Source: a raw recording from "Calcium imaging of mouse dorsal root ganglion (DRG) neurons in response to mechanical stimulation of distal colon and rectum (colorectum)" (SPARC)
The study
The authors image mouse DRGs ex vivo, still connected to the colorectum, to characterize how colorectal afferents respond to mechanical and chemical stimuli and where their cell bodies lie in thoracolumbar and lumbosacral ganglia.

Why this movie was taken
It is one of many recordings across mice, ganglia and stimuli. It shows the L6 DRG of a female, 16 weeks, zymosan group. VGLUT2 sensory neurons express GCaMP6f (brighter when calcium rises); widefield. The stimulus, read from the file name, is probably graded colorectal distension (15 to 60 mmHg); onset times are not recorded. Only a small share of a ganglion's neurons serve the colon. Top panel: fluorescence as deposited, reduced in size. Bottom: same field, aligned, each spot's rise over baseline relative to its surroundings (black none, white 8%), lightly smoothed in space and time; it hides field-wide changes, and focus shifts, movement or debris can light it up. Rings or crescents appearing when tissue shifts are probably dust. 175 frames, 0 to about 35 s (timed from this mouse's other recordings), one in 12 of 2100 kept, so brief events can be missed. Scale unknown.

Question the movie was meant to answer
Do any neurons in this ganglion change calcium during the recording, and if so which, when and for how long?

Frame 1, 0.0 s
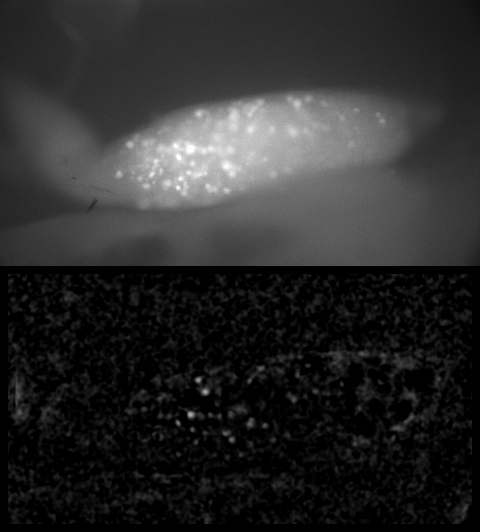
The L6 dorsal root ganglion holds the cell bodies of sensory neurons whose single axon splits, one branch running to peripheral tissue and the other to the spinal cord. In mice, L6 carries pelvic-nerve afferents from the distal colon and rectum, mixed with a majority serving skin, muscle and other organs. When the gut wall is stretched, mechanosensitive endings fire; the spikes reach the soma, open voltage-gated calcium channels, and GCaMP6f in these VGLUT2 neurons brightens, then fades as calcium is pumped out. Graded distension, if that is the stimulus, would ask which cells respond and at what pressure. Zymosan is used to inflame the colon and can sensitize such afferents.

The ganglion now appears largely quiet. Its many bright, round somata, crowded toward one tapering end, show reporter-filled neurons, but standing brightness mixes expression, depth and resting calcium, so it does not prove firing. A handful of soma-sized spots in the middle of the ganglion sit modestly above baseline, perhaps from spontaneous activity or calcium left from earlier firing. Several show together, and faint signal also follows the ganglion's edge, so a slight shift or focus change is at least as likely. Whether they decay independently will help decide.

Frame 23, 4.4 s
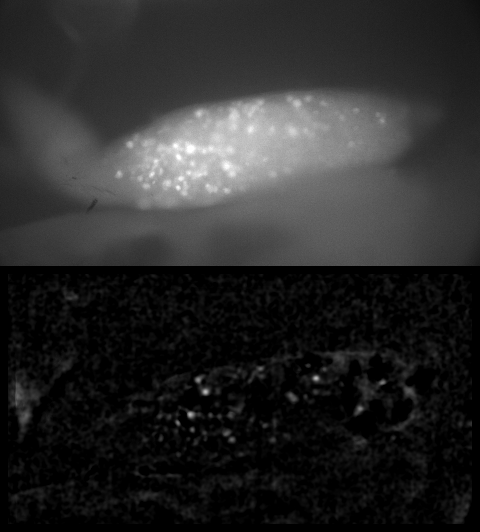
The ganglion is at rest, with no volley of afferent firing, but a few neurons probably show ongoing activity. The ganglion itself stays put, so movement is a poor explanation for single somata that change.

One soma toward the blunter end brightens by about 5% between roughly 1 and 3 s and then holds, as calcium would during repetitive firing. Two smaller spots nearer that end rise by a few percent and fluctuate. In the middle of the ganglion, a lower soma fades between about 1.5 and 2.5 s, at a speed that suits calcium clearance. These neurons could serve any tissue, and none is tied to a stimulus.

The other mid-ganglion somata hold nearly the same level together for more than 4 s. A brief burst would usually have faded by then, so this is either steady firing or simply a fixed offset from the baseline used for display. Broad signal in the nerve or root tissue beyond the tapering end fades in one place and grows in another, so that tissue moves slowly while the ganglion does not.

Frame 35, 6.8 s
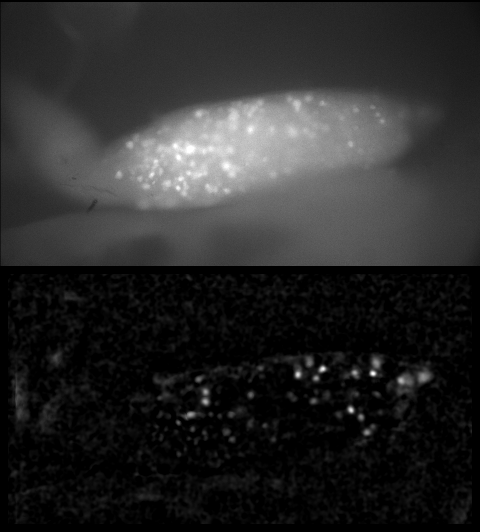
A volley of afferent firing reaches the ganglion, most clearly at its blunter end. From 5.8 s, at least fifteen soma-sized spots brighten, the quickest within 0.2 s and most by 6.4 s, with raw fluorescence rising by about 2 to 13%. Some somata emerge where none stood out before. One mid-ganglion soma rises by about 9% in step with them.

The nerve or root beyond the tapering end is pulled at 5.6 to 6.0 s, as the rise begins, so the colorectum is probably being stretched. In published work on this preparation, distension is applied in 5 s steps of 15, 30, 45 and 60 mmHg (PMC6513768), and this would suit the first step; pressure was not recorded here.

A focus change explains the group poorly. The ganglion moves by less than 1% of its length, and several bright somata standing among the responders barely change. The dark patches close because those places had been below their own baseline. The broad glow where tissue leaves the blunter end rises by about 7% with the group and could be active axons or deeper somata. The neuron that brightened earlier among these somata shows no clear added rise.

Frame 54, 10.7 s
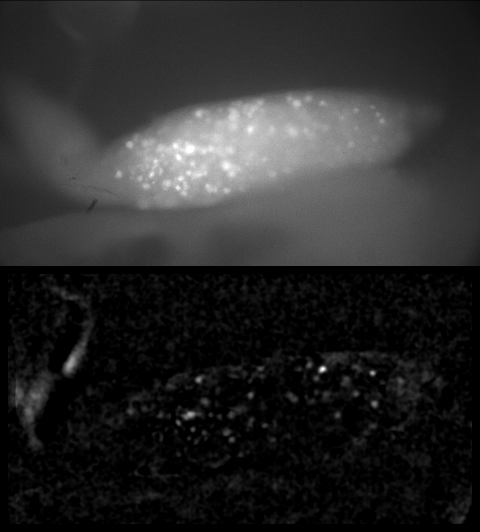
The responding neurons hold raised calcium through the pull, many of them adapting. Over about 4 s some blunt-end somata lose a third to three quarters of their rise while the ganglion stays in the same position, and others barely decline. A shared focus drift would not give each cell its own time course; slowly adapting stretch endings with different adaptation rates would. One blunt-end neuron joins late, at about 8 s, and then fluctuates, as separate bursts would produce.

The soma near the ganglion's upper edge stays about 7% above baseline, one of the steadiest responders. In the middle of the ganglion, one of two adjacent somata loses its starting brightness between about 6 and 10.5 s while the other holds its new rise, so the first is probably a separately active neuron falling silent.

At 10.5 to 10.7 s the nerve or root slips abruptly and the ganglion returns to its starting position. This probably marks the end of the distension step, about 5 s after it began. Most somata have only begun to fade by then.

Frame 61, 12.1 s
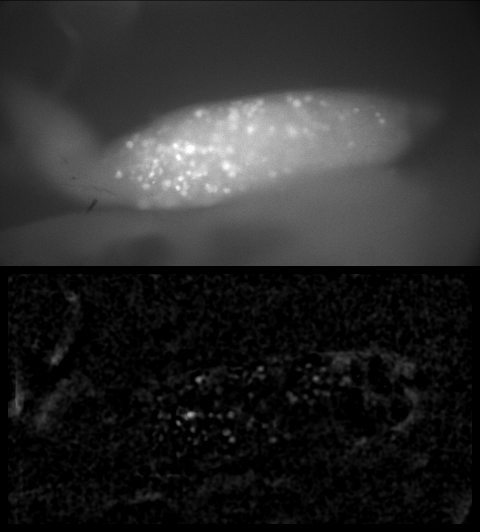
The blunt-end neurons are clearing their calcium after the probable end of the stretch. The ganglion is already back in its starting position by 10.7 s, yet the responders keep falling for about another second, reaching half of their decline near 11.1 s. Focus would have returned with the tissue, whereas calcium clearance takes about this long.

The neuron near the upper edge, which held its rise longest, falls from about 7% to 1% between 10.9 and 12.1 s. Two small somata nearer the blunt end fade over the same interval. Dark patches reopen among them because those cells drop below their display baseline. Recovery is incomplete: one strong responder is still about 4% up, and the late-joining neuron is only slowly losing its signal.

The mid-ganglion somata hold nearly steady, consistent with a fixed offset. Beyond the tapering end, the nerve or root's bright strips fade by 11.7 to 11.9 s, and a displaced strip and a broad patch appear at 12.1 s, so the tissue is being pulled again.

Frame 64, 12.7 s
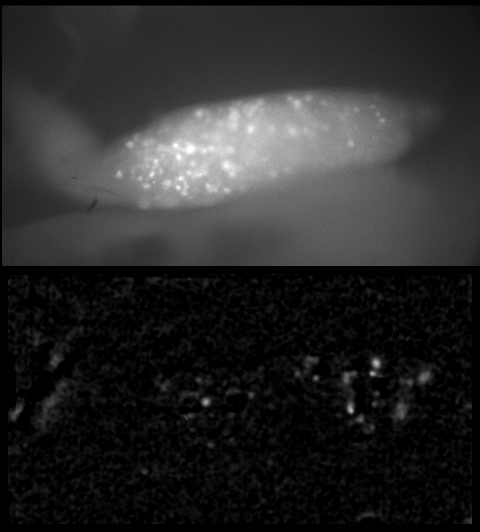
A second volley of firing begins as the ganglion is pulled again, probably by a stronger distension step. Between 12.3 and 12.7 s most blunt-end responders brighten afresh, in the same places as before. The pull is already more than twice as large as the first, yet the somata rise to similar levels, as expected if firing rather than displacement sets their brightness. A soma at the upper edge that hardly answered the first pull now starts to brighten, which suggests a higher threshold, although the moving edge makes this less certain. The upper-edge neuron beside it, active last time, stays dim.

The mid-ganglion soma that brightens at 12.5 s and persists rose with the first pull too, so it is a repeat responder. Its steady neighbours lose most of their signal within about 0.4 s, too fast for calcium clearance and locked to the movement, so that loss is displacement or blur. The dark, rimmed patches opening there are probably dust left behind as the tissue slides.

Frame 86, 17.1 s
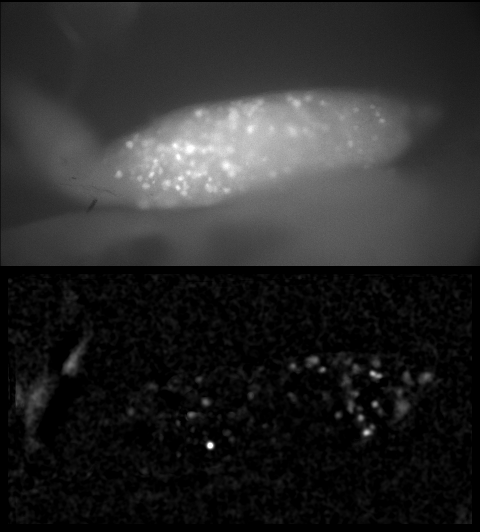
The blunt-end neurons keep firing through the second pull, and one L6 neuron near the ganglion's lower edge, close to the crowded somata, is newly active. Its raw fluorescence starts to rise at 12.7 s, is up by about 8% at 13.5 s and reaches about 12% by 16 to 17 s. It rises alone in its neighbourhood, without a paired dark patch, and survives the nerve's slip at 17.1 s, so movement fits poorly. A hold of over 3 s suggests repeated spikes keeping calcium entry ahead of clearance. It was silent in the first pull, so a higher threshold or unrelated firing are both possible; a colonic target is not shown.

The blunt-end responders follow their own courses while the ganglion stays put. One lower soma fades after about 14.5 s and another near the upper margin roughly halves, as adapting afferents would, while the strongest hold. The two upper-edge neurons climb slowly, one of them only from about 14 s.

At 17.1 s the nerve slips and the ganglion moves most of the way back, probably the end of the second step.

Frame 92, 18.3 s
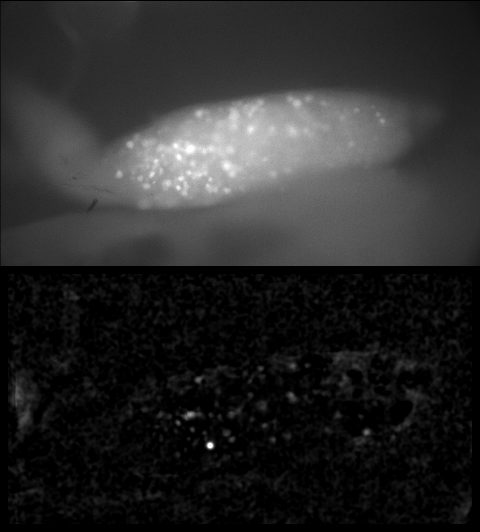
The neuron near the lower edge still holds raised calcium, now for nearly 5 s, although the ganglion has slid back. Its soma stays compact and bright while tissue on both sides changes, so repeated firing is the best reading, and firing that outlasts the stretch is not simply following it. Because it sits at the top of the display range, a changing rate could be hidden.

The blunt-end neurons are clearing their calcium again. The tissue is back by about 17.3 s, but their signal falls over roughly the next second, with half of the decline gone near 17.5 s. That lag, the same as after the first pull, fits calcium clearance better than defocus. One lower soma peaks at 17.1 to 17.3 s and fades more slowly than the rest, so its last spikes probably came later. The dark patches open where responders drop below their baseline.

The nerve or root's displaced strips fade over the same second as it settles. Among the crowded somata, one spot fades as a neighbour and several tiny spots brighten slightly, more like resettling tissue than recruited neurons.

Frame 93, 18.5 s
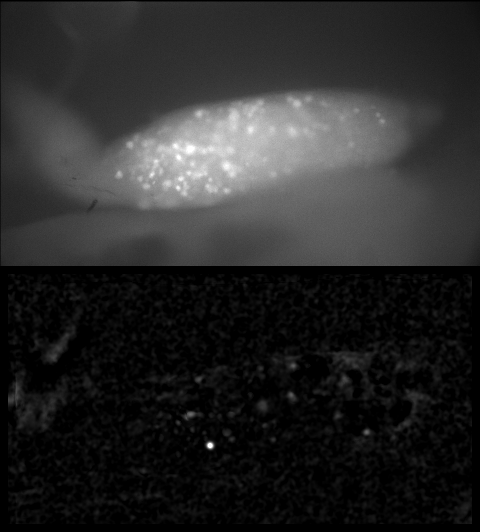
The nerve or root beyond the tapering end is being pulled again, while the lower-edge neuron keeps its calcium high. Within 0.2 s, a displaced strip and a broad patch, separated by a dark band, appear in that tissue. Axonal calcium would not produce this paired pattern.

The neuron near the lower edge stays compact and about equally bright through the tug, now about 5 s after its rise, which further favours repeated firing over displacement. The tiny spots among the crowded somata dim together, too quickly and jointly for separate calcium clearance, supporting resettling tissue. The blunt-end responders are near their low point between volleys, their dark patches still open.

Similar tugs near 5.8 and 12.1 s each came with a fresh rise in the blunt-end group. If these are distension steps, as seems likely, the group's next rise should follow within a few tenths of a second.

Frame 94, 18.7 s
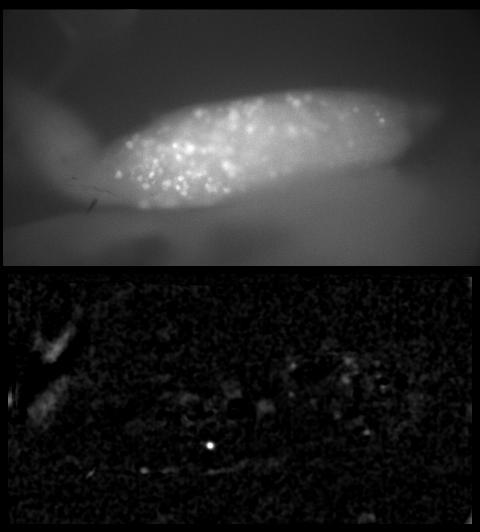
The whole ganglion is being pulled now, not just the nerve or root, and the first blunt-end neurons are beginning to respond. Within 0.2 s the alignment shift jumps further than in either earlier pull, the raw fluorescence softens slightly across the crowded somata, and the strips beyond the tapering end sharpen around their dark band. A few small spots at the blunt end brighten where responders stood before, so early calcium entry is likely, although it is still faint. This suits a third, stronger distension step.

A faint rim lights along the ganglion's lower edge, and one soma near the tapering end brightens on that same line, so displacement explains it better than calcium entry. Two spots in the middle of the ganglion largely vanish in this one step, too fast for ordinary GCaMP6f decay, while a dark patch opens near them, so that change too is movement.

The neuron near the lower edge remains compact and just as bright, so sustained calcium entry is still the best reading for it.

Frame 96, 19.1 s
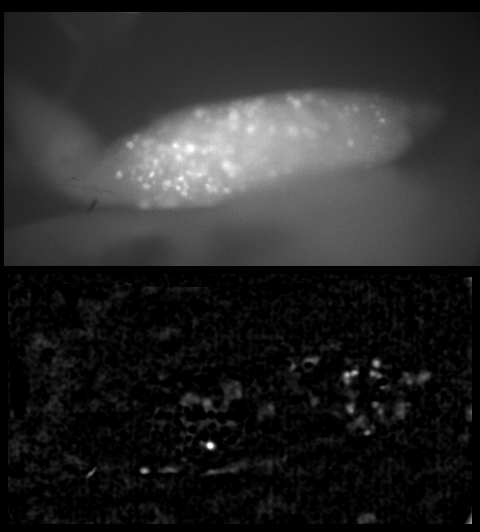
The blunt-end neurons fire a third volley as the ganglion reaches its new pulled position. Their somata brighten within 0.4 s, in the places that rose with the two earlier pulls. The ganglion is displaced nearly twice as far as in the second pull, yet the group rises only to a similar level, so displacement does not set its brightness. A small focus gain toward the blunt tip may sharpen a few cells. One neuron that adapted strongly last time rises again, which suggests its ending recovered during the short release.

The neuron near the lower edge stays compact and bright, still consistent with sustained firing, so its first bout now spans a release and the next pull. A honeycomb of dark patches opens among the crowded somata above it, which marks blur and displacement of resident cells. The soma near the tapering end brightens with the ganglion's rim, again marking displacement.

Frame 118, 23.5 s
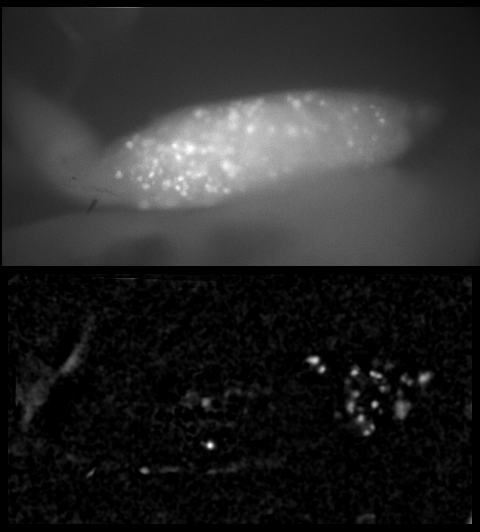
The neuron near the lower edge slows or stops and then resumes firing, out of step with the pull. Its calcium holds until about 20.5 s, falls to roughly a quarter of its peak by 22.6 s and climbs again from 23.0 s. The ganglion keeps one position through the fall and the start of the new rise, and releases only at 23.4 to 23.6 s, so movement causes neither. It may be intermittently active for reasons unrelated to gut pressure.

The blunt-end group keeps firing through this third pull, most neurons nearly level and a few adapting. One central soma among them behaves separately: it brightens stepwise to about 13% by 21.3 to 22.2 s and then eases, as repeated bursts of one neuron would produce. An upper-edge neuron that lagged in the second pull again rises late, from about 20.5 s, while its neighbour stays strong. Such different delays suggest afferents with different thresholds or adaptation.

At the release the tapering-end soma fades with the rim, supporting displacement.

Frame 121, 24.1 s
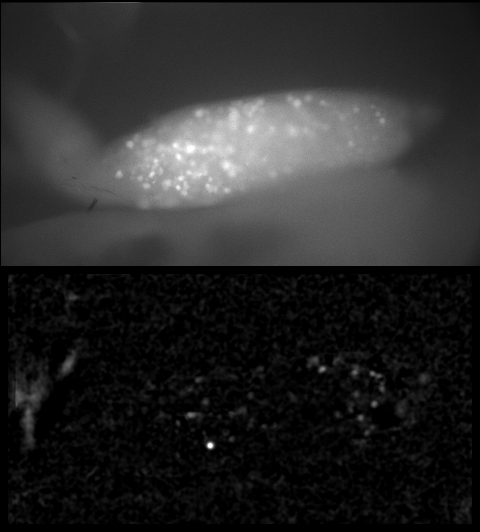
The neuron near the ganglion's lower edge has resumed repetitive firing, and its calcium is now held high while the ganglion slides back. Its soma stays bright and compact from 23.5 to 24.1 s as the alignment shift shrinks and the rim disappears. This cell has been both bright and dim in the pulled position, so position alone does not set its signal.

The blunt-end neurons are clearing calcium after a third release. The tissue covers most of its return by 23.8 s, but the group reaches half of its decline only near 24.2 s. A lag of this kind has followed every release so far, and it fits calcium falling once stretch-driven firing stops. The dark patch opening among them is a cell dropping below its baseline.

The tapering-end soma vanishes with the rim, as expected of displacement. The nerve's strips strengthen at 23.7 s, then partly fade. Faint, flattened spots among the crowded somata suggest shifting tissue.

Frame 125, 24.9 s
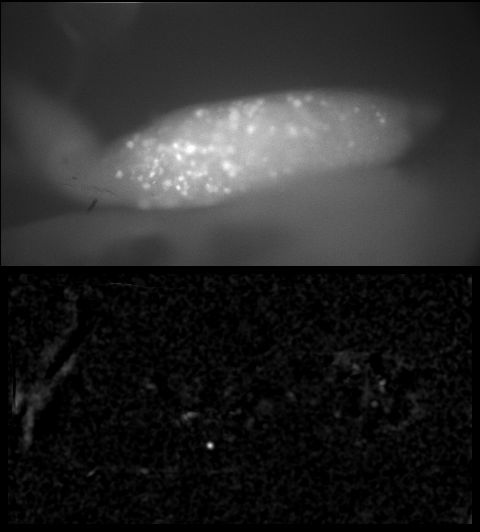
The neuron near the ganglion's lower edge has probably slowed or stopped firing, and its calcium is starting to clear. Its soma is still strong at 24.3 s, slightly smaller and dimmer by 24.5 to 24.7 s, and clearly weaker, though still well above baseline, at 24.9 s. The decline begins while the ganglion is still, so it is not displacement. This second bout held high calcium for only one to two seconds, against about 7 s for the first, and both bouts crossed changes in gut stretch without following them, which suggests intermittent firing of its own.

The blunt-end neurons are near their low point between volleys, several still a few percent above their starting level because the release has lasted little more than a second. Incomplete clearance would make any new response start from a raised floor.

At 24.9 s the nerve or root shifts abruptly again, with a dark band splitting its strips, and the flattened spots among the crowded somata weaken together, as expected for moving tissue. No new neuron is recruited.

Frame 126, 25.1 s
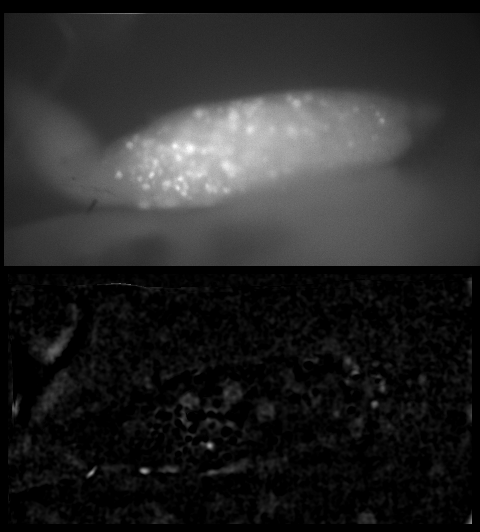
The whole ganglion is being pulled again with its nerve or root, and already as far as in the third pull. Within 0.2 s the alignment shift jumps, the nerve's strips rearrange around a wide dark band, and the ganglion's lower rim lights up together with the tapering-end soma, which again marks displacement. The crowded somata soften in the raw fluorescence as the honeycomb reopens over them, so blur is lowering many somata at once. At the blunt end the responders have scarcely begun to rise.

The neuron near the lower edge dims further but stays above baseline. Calcium clearance probably continues, with blur adding to the drop.

Pulls began near 5.8, 12.2, 18.6 and now 25.0 s. The first three lasted about 5 s each, and each was larger than the one before. That is what computer-controlled distension in rising 5 s steps would do to an attached ganglion (PMC6513768), and gut contractions or perfusion would not be expected to grow so regularly. The lower-edge neuron's rises do not follow these steps.

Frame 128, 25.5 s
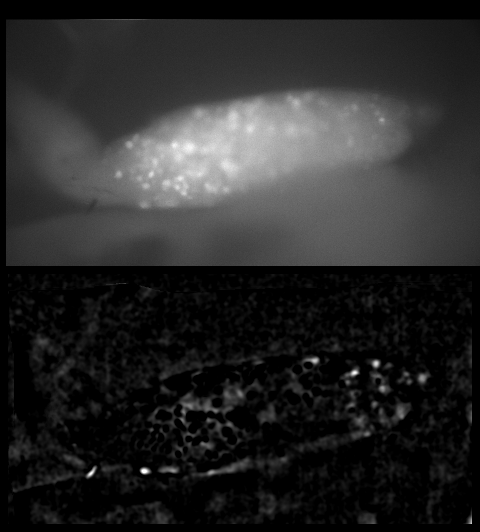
The blunt-end neurons begin a fourth volley as the ganglion completes its largest pull. Most of the same somata brighten between 25.3 and 25.5 s, including the upper-edge soma that stayed nearly quiet in the first pull, and two near the upper margin rise by about 7 to 8% in 0.2 to 0.4 s. The pull now exceeds the third by almost half, yet their brightness does not scale with it. One strong early responder adds little to its leftover signal, which suggests that its ending has adapted. Displacement contributes to some of the sharpness here, since a dark patch lies beside the upper-edge soma.

The neuron near the lower edge is finishing its second bout, its calcium now well down. Its soma is compact at 25.1 s, dimmer at 25.3 s and barely distinct by 25.5 s. Blur is deepening too, because the honeycomb widens around it, but this cell stayed bright when a smaller honeycomb opened at about 19 s, so calcium clearance probably accounts for much of the fall.

The alignment shift grows, the nerve's strips fade, and the rim extends along most of the lower edge.

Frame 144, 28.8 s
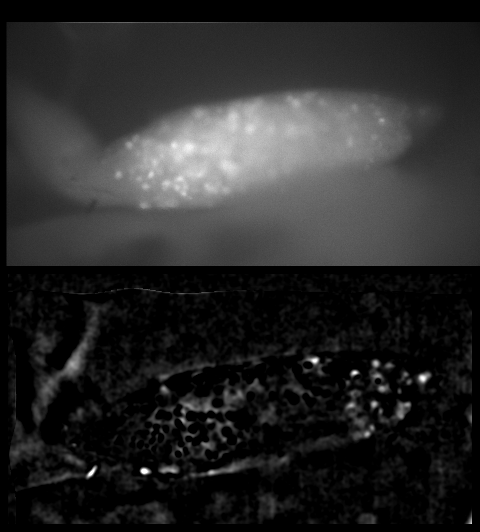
The ganglion is held in its most displaced position, and the blunt-end neurons keep firing through it. Most hold a nearly steady rise of a few to about 14% from 26 to 28.8 s, with small independent fluctuations, as slowly adapting stretch afferents would under constant pressure. One strong early responder stays only slightly above its pre-pull level, so it has probably adapted. A soma between the crowded cells and the upper edge, which showed at most brief flickers in earlier pulls, rises by about 5 to 6% near 25.7 s and holds. It is probably a newly recruited neuron, perhaps one with a high threshold, although blur is strong around it.

The neuron near the lower edge stays low, with two small bumps near 27.0 and 28.5 s that could be brief bursts. Blur exceeds that at 19 s, so its activity may be partly hidden.

The rim, the tapering-end soma and the honeycomb over the crowded somata barely change, as a fixed displacement would produce. At 28.8 s the nerve or root abruptly shifts while the ganglion still holds.

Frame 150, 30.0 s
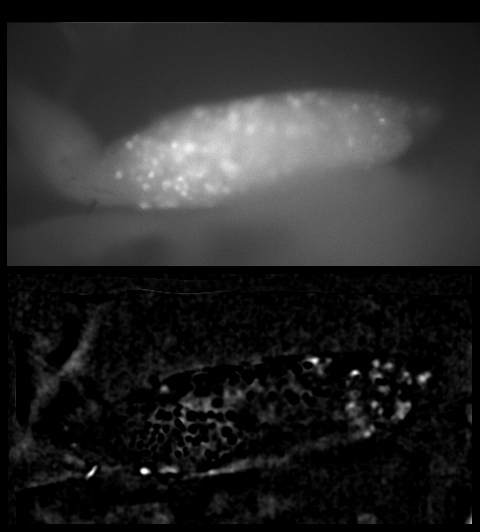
The blunt-end neurons keep their calcium raised as the largest pull nears 5 s. Their somata stay bright with little decline through 30.0 s, so most are slowly adapting on this time scale. The newly active soma between the crowded cells and the upper edge also holds its rise. The neuron near the lower edge stays low, though blur over the crowded region could hide weak firing.

The rim, the bright tapering-end soma and the honeycomb over the crowded somata persist, so the ganglion has not been released. The nerve or root strip weakens gradually until about 29.8 s, so the shift at 28.8 s settled without freeing the ganglion. At 30.0 s the strip broadens, the dark area beside it reopens and the rim begins to weaken, which may be the start of release. The hold would then match the earlier ones in length, as fixed distension steps should. If the blunt-end signal outlasts the ganglion's return, calcium clearance rather than focus would explain its fall.

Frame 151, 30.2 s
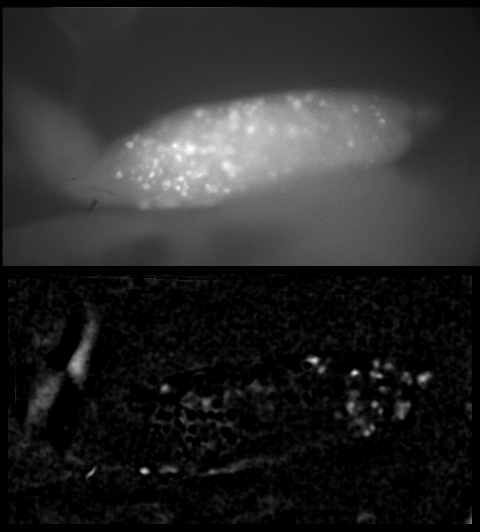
The ganglion is released, and the blunt-end neurons stay bright as it slides back. Within 0.2 s the ganglion covers about two thirds of its return, while the blunt-end responders as a group do not dim. If focus or position had lit them, they should have faded with the movement; calcium that has yet to be cleared explains this better. The newly active soma between the crowded cells and the upper edge also keeps its rise.

The crowded somata become crisper in the raw fluorescence as much of the honeycomb over them closes, and many sharpen together, so there returning focus is the cause. The mid-ganglion responder becomes more distinct in the same step, so blur had probably hidden part of its raised calcium. The rim and the tapering-end soma weaken together, as displacement predicts, and the nerve or root forms strong paired strips around a dark band.

The neuron near the lower edge does not reappear, so this return to position does not by itself light it up.

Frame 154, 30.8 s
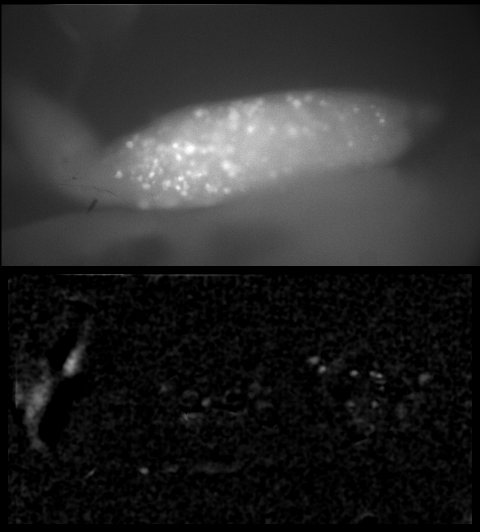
The blunt-end neurons are clearing their calcium now that the stretch has probably ended. Their somata lose about half of their signal by 30.8 to 31 s, each at its own rate, although most of the ganglion's return was over by 30.4 s. Features set by position, such as the rim and the honeycomb, dropped within the first 0.2 to 0.4 s, so the slower fall in the responders is best read as calcium decay after stretch-driven firing stops. The soma between the crowded cells and the upper edge fades from about 6% to under 2%, which supports a real response there too.

The neuron near the lower edge stays near baseline through 30.8 s, although the ganglion returns to nearly the same position as at 24 s, when this cell was bright. That again argues that its second bout was firing and not movement.

The tapering-end soma dims with the rim, marking displacement. The nerve or root strips weaken but keep their dark bands, so that tissue has not settled. No new neuron is recruited.

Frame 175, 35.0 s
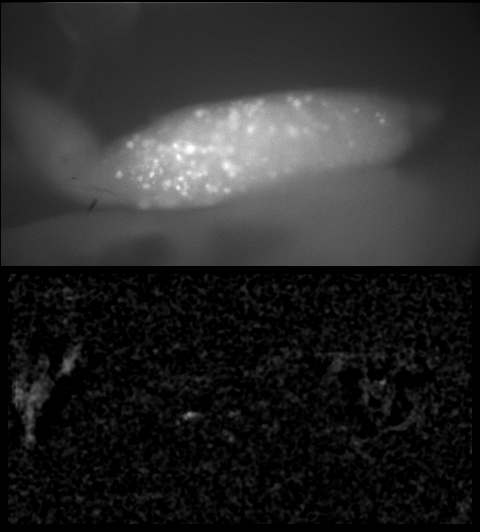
The neuron near the lower edge has most likely fired a third, shorter bout. Its soma rises by 31.4 s, is bright and compact at 32.2 to 33.0 s, dims by 33.6 s and is almost gone by 34.2 s. The nerve strips and alignment barely change during its rise and fall, and its neighbours do not follow, so this is clean evidence of calcium entry and clearance. The bouts, about 7, 1 to 2 and 2 s at high calcium, start and stop without regard to the pulls, and this one comes with no pull at all. Intermittent ongoing firing fits best; a colonic drive is unproven.

No fifth pull appears, as expected if the four rising distension steps are complete. The blunt-end neurons fade back toward their starting level, and the dark patches widen there because resting cells lie below the display baseline. They stay quiet for the rest of the recording, which ties their earlier rises to the pulls. One small soma there recovers its early brightness by about 33.6 s and then fluctuates, a weak candidate for ongoing activity between stimuli.

